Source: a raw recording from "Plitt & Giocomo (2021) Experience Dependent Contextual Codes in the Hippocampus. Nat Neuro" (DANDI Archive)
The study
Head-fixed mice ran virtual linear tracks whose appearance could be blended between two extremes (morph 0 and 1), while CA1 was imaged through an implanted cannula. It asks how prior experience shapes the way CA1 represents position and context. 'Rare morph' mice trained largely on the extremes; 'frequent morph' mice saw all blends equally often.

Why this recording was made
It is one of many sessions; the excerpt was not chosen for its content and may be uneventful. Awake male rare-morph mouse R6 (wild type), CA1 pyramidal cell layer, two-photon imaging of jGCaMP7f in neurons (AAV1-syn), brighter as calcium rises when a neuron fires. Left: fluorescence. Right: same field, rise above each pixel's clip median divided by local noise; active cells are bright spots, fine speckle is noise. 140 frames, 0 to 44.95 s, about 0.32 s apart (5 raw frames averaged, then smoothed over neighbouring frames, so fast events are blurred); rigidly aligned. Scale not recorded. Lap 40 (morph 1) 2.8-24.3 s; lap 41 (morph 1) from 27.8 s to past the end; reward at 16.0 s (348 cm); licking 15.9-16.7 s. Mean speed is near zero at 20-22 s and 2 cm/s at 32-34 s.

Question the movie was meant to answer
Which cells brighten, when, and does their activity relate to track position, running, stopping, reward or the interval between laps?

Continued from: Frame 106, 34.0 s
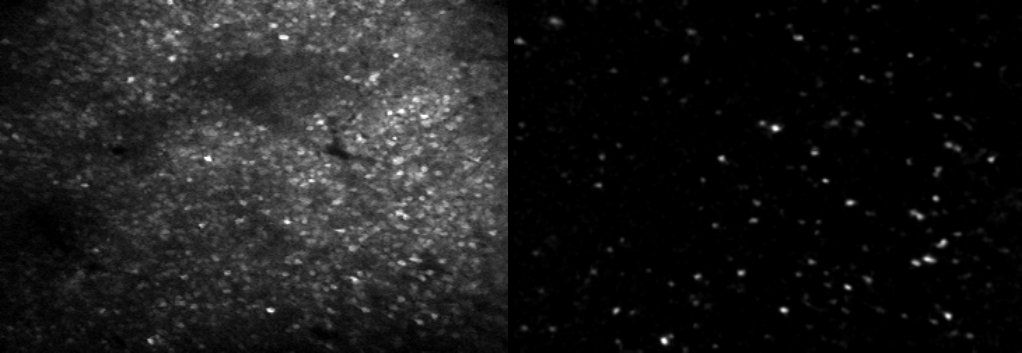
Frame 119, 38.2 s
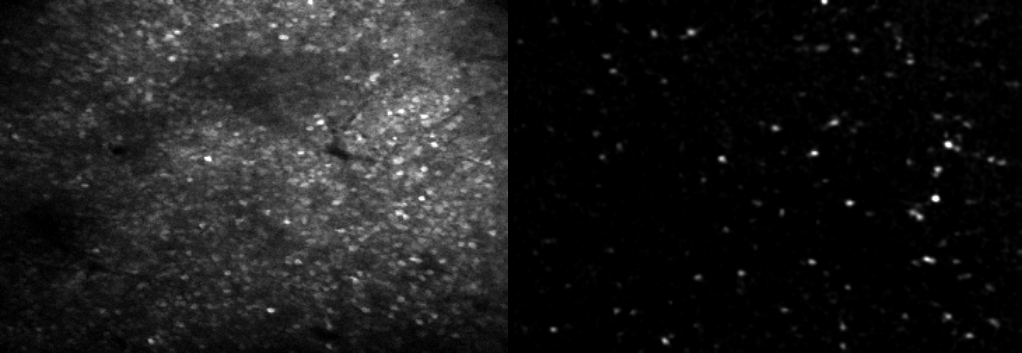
CA1 holds a small set of cells through the halt and then resumes its sequence when the mouse moves on. Listed position barely changes from 34 to 36 s (164 to 167 cm), then reaches about 224 cm by 38.2 s. In the well-labelled region, two cells already visible at 34.0 s strengthen by 34.6-35.2 s and remain bright to 38.2 s, while a lower neighbour fades by about 35.2 s and the cell near the centre from about 34.6 s. Two cells high in the dimmer-labelled part rise at different times, one already weak at 34.0 s and the other from about 34.9 s; both are strongest at 35.9-36.5 s and then decline, among about a dozen cells joining near 35.5-36 s.

The two sustained cells outlast a brief jGCaMP7f transient, so they probably keep firing. Both were silent when the mouse crossed this place in lap 40, so a stable place field does not explain them; the halt, or a field formed this lap, could. While the mouse is halted, rising cells match lap 40 no better than chance. After about 37 s, running at 29 cm/s, they again match lap 40 at the same positions, though that point now comes about 3 s later in the lap. The sequence therefore seems to wait for the mouse rather than run on with time.

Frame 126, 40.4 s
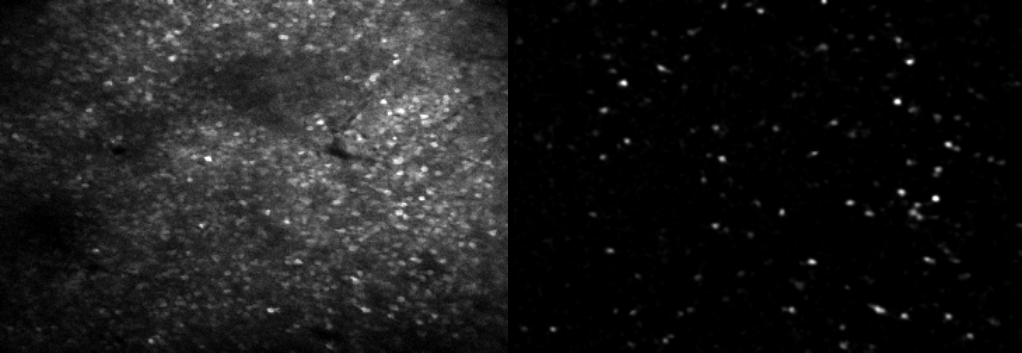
CA1 returns to staggered recruitment in lap 41, handing activity on cell by cell in an order set by position. An elongated cell low in the well-labelled region is faint at 38.5 s, strong by 39.5-39.8 s and fading by 40.4 s, the faster rise and slower fall expected of a burst reported by jGCaMP7f. It is the cell that peaked at 11-12 s in lap 40, and both peaks fall near 265-280 cm, although this one comes about 3 s later in the lap. One cell high in the dimmer-labelled part is strong by 39.8 s. Another, above the sustained pair, emerges at about 39.1-39.5 s and is among the brightest by 40.4 s, in raw fluorescence too.

The mouse runs from about 226 to 290 cm at 28 then 17 cm/s. Of 50 rising cells, 23 also rose over the same stretch of lap 40, against about seven expected; matching by elapsed time gives 11, near the nine expected. Place coding therefore fits better than elapsed time. Of the two sustained cells, one weakens by 40.4 s while its neighbour holds, so a shared low-speed state alone no longer explains both. A small cell beside the holder builds from about 39.1 s as another bright cell near the centre fades, which a uniform focus shift would not produce.

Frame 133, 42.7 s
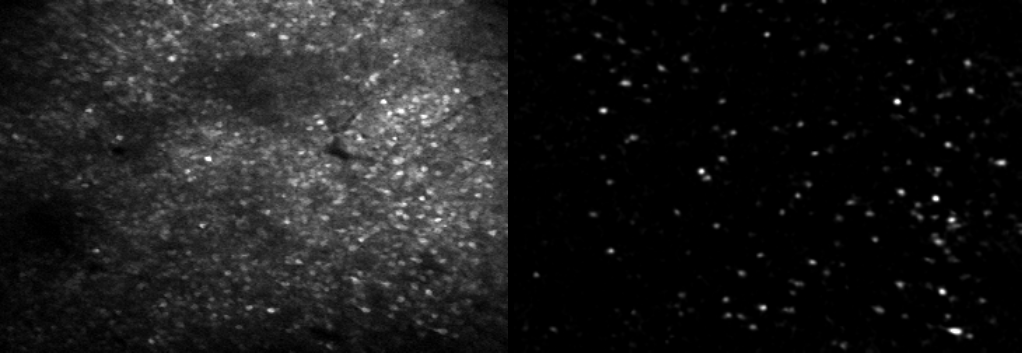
CA1 hands activity to several cells in turn as the mouse slows from about 290 to 330 cm, and no reward or licking is recorded here that could have triggered them. One cell low in the well-labelled region is already moderate at 41.1 s, strong by 41.7-42.0 s and slightly weaker by 42.7 s. A neighbour near the sheet's lower edge and another at the outer edge are clear by 42.0 s. A cell near the middle of the sheet emerges from about 41.4 s and is among the brightest by 42.7 s. Meanwhile the elongated cell from 39.5 s keeps fading, as does a bright cell high in the dimmer-labelled part, while one near it strengthens.

Many are cells that fired on this stretch of lap 40: 44 of 83 risers are shared, against about 15 expected, and the middle cell rose at about 329 cm then and 321 cm now. Matching by elapsed time gives 15, little above the 12 expected, because the halt has delayed this lap by nearly 3 s. Successive place fields therefore fit well and elapsed time does not. Slowing and the approach to the reward site coincide with position in both laps, so they remain possible influences. The long-sustained cell still holds, so it is not confined to this handover.

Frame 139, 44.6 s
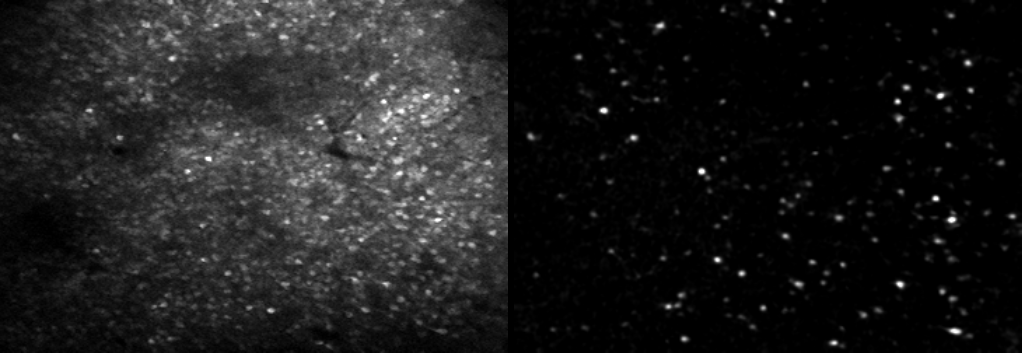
CA1 keeps handing activity from cell to cell as the excerpt closes, still within lap 41 and near 330-354 cm. Low in the middle of the sheet, one cell builds from 42.7 s and is strongest by about 43.7-44.0 s. A close neighbour appears only at 44.0 s and is bright by 44.6 s, as the first begins to dim. In the well-labelled region, the long-sustained cell remains bright, down only slightly, while neighbours emerge from about 43.3 s. The low cell that was strong at 42.0 s fades. The middle cell bright at 42.7 s keeps strengthening.

These offset rises and falls probably reflect place cells with successive fields on the approach to the reward site, with slowing to about 13 cm/s also possible. The recurrence is partial: 16 of 61 rising cells also rose over this stretch of lap 40, against about eight expected. Several of the latest, including the two low middle cells, barely fired there, so they are new to this lap.

Across the clip, cells recur at matching track positions in both laps, and also in the interval before each lap. The halt in lap 41 delayed the sequence instead of letting it run on, so position orders the activity better than elapsed time. The cells recruited around the two slow periods are different ones.

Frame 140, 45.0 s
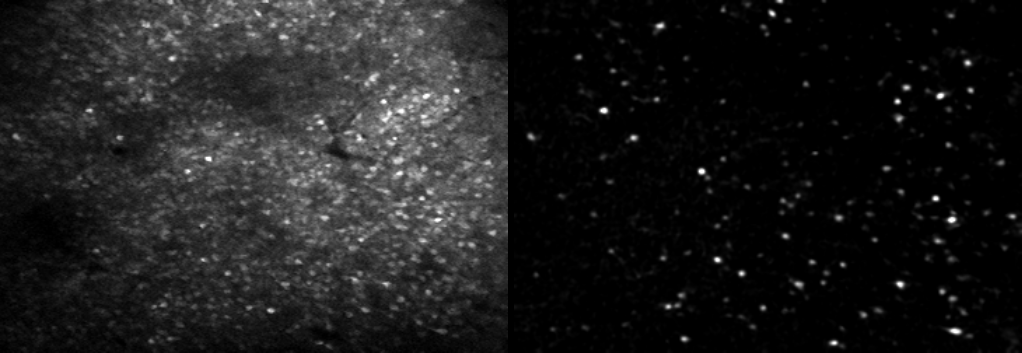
CA1 holds the same active set in this last 0.3 s, with no cell clearly switching on or off. The middle cell that has been bright since 42.7 s stays strong. Low in the middle of the sheet, neighbouring active cells remain bright side by side, so the handover described at 44.6 s goes no further here.

This steadiness says little about spiking. The step is a single frame, smoothing mixes it with its neighbours, and jGCaMP7f calcium signals outlast the spikes that cause them, so cells could have stopped firing without yet dimming. Lap 41 continues beyond the clip, with the mouse just past 350 cm and no reward or licking recorded in this lap so far. Cells shared with lap 40 at this position are best read as place or reward-site cells, which the single delivery in the clip cannot separate, while the cells new to this lap stay unexplained.

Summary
CA1 pyramidal neurons combine entorhinal and CA3 input, and their firing raises calcium that jGCaMP7f reports with a lag. Throughout the clip only a scattered minority was clearly above its own median, and the active set kept changing. The opening set gave way to new cells in the interval and at the start of lap 40, then faded by about 7 s. Activity passed between cells in staggered order through the lap, with a closer group at 13.5-14.0 s as the mouse slowed before reward. No population-wide burst followed reward at 16.0 s. Around the near-stop (20-22 s, 431 cm) about fifty cells joined, and many persisted past the lap's end. The next interval and lap 41 then replayed much of the earlier order: the same cells rose before the lap, at its start and at matching positions. During the halt near 165 cm the match to lap 40 broke down, and it resumed when the mouse moved on. The diffuse background rose and fell with running speed, which limits the faintest cells; the vessel and inactive tissue stayed stable, so focus shift is a minor concern. Frame smoothing blurs exact onsets.

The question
Activity relates clearly to track position. The cells rising at a given place in lap 41 best match those rising near the same place in lap 40, usually within about 15 cm. Before the halt, position and elapsed time cannot be separated. After it, lap 41 runs about 3-5 s late, and position still fits: at 290-330 cm, 44 of 83 rising cells are shared by position (about 15 expected), but only 15 by elapsed time (12 expected). Two laps with similar slowing near reward leave speed as a partial alternative there. The interval also has its own repeatable set: 27 cells rose before both laps (about 5 expected), and one elongated cell switched on strongly only around the end of lap 40. Stopping recruited many cells at 20-22 s, but the slow stretch of lap 41 recruited different ones. Reward is weakly tested, with one delivery: some cells rose before it and about ten around it.

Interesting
1. The sequence appears to wait. During the lap 41 halt, rising cells match nothing in lap 40, and afterwards the order resumes from the same place. I am fairly confident, though this rests on two laps. Aligning many laps with and without halts by position and by time would test it.

2. The cells recruited in the two slow periods hardly overlap (6 shared, about 9 expected by chance), and two that stayed bright for many seconds in lap 41 were silent in lap 40. Another session from this mouse also shows its densest recruitment at a stop. These may be place-specific immobility firing, which CA1 shows in other work (PMC13400744), ripple-related firing or newly formed fields. Confidence in the cause is low. Repeated stops at the same and different places, with ripple recordings, would separate these.

3. Neighbours that exchange or share activity look striking but are probably chance: across the clip, close cells were no more correlated, or opposed, than distant ones. This agrees with the absence of topography reported for CA1 place cells (PMC12933062). Confidence is moderate, since touching cells can mix optically. Traces from separated cells over a whole session would settle it.

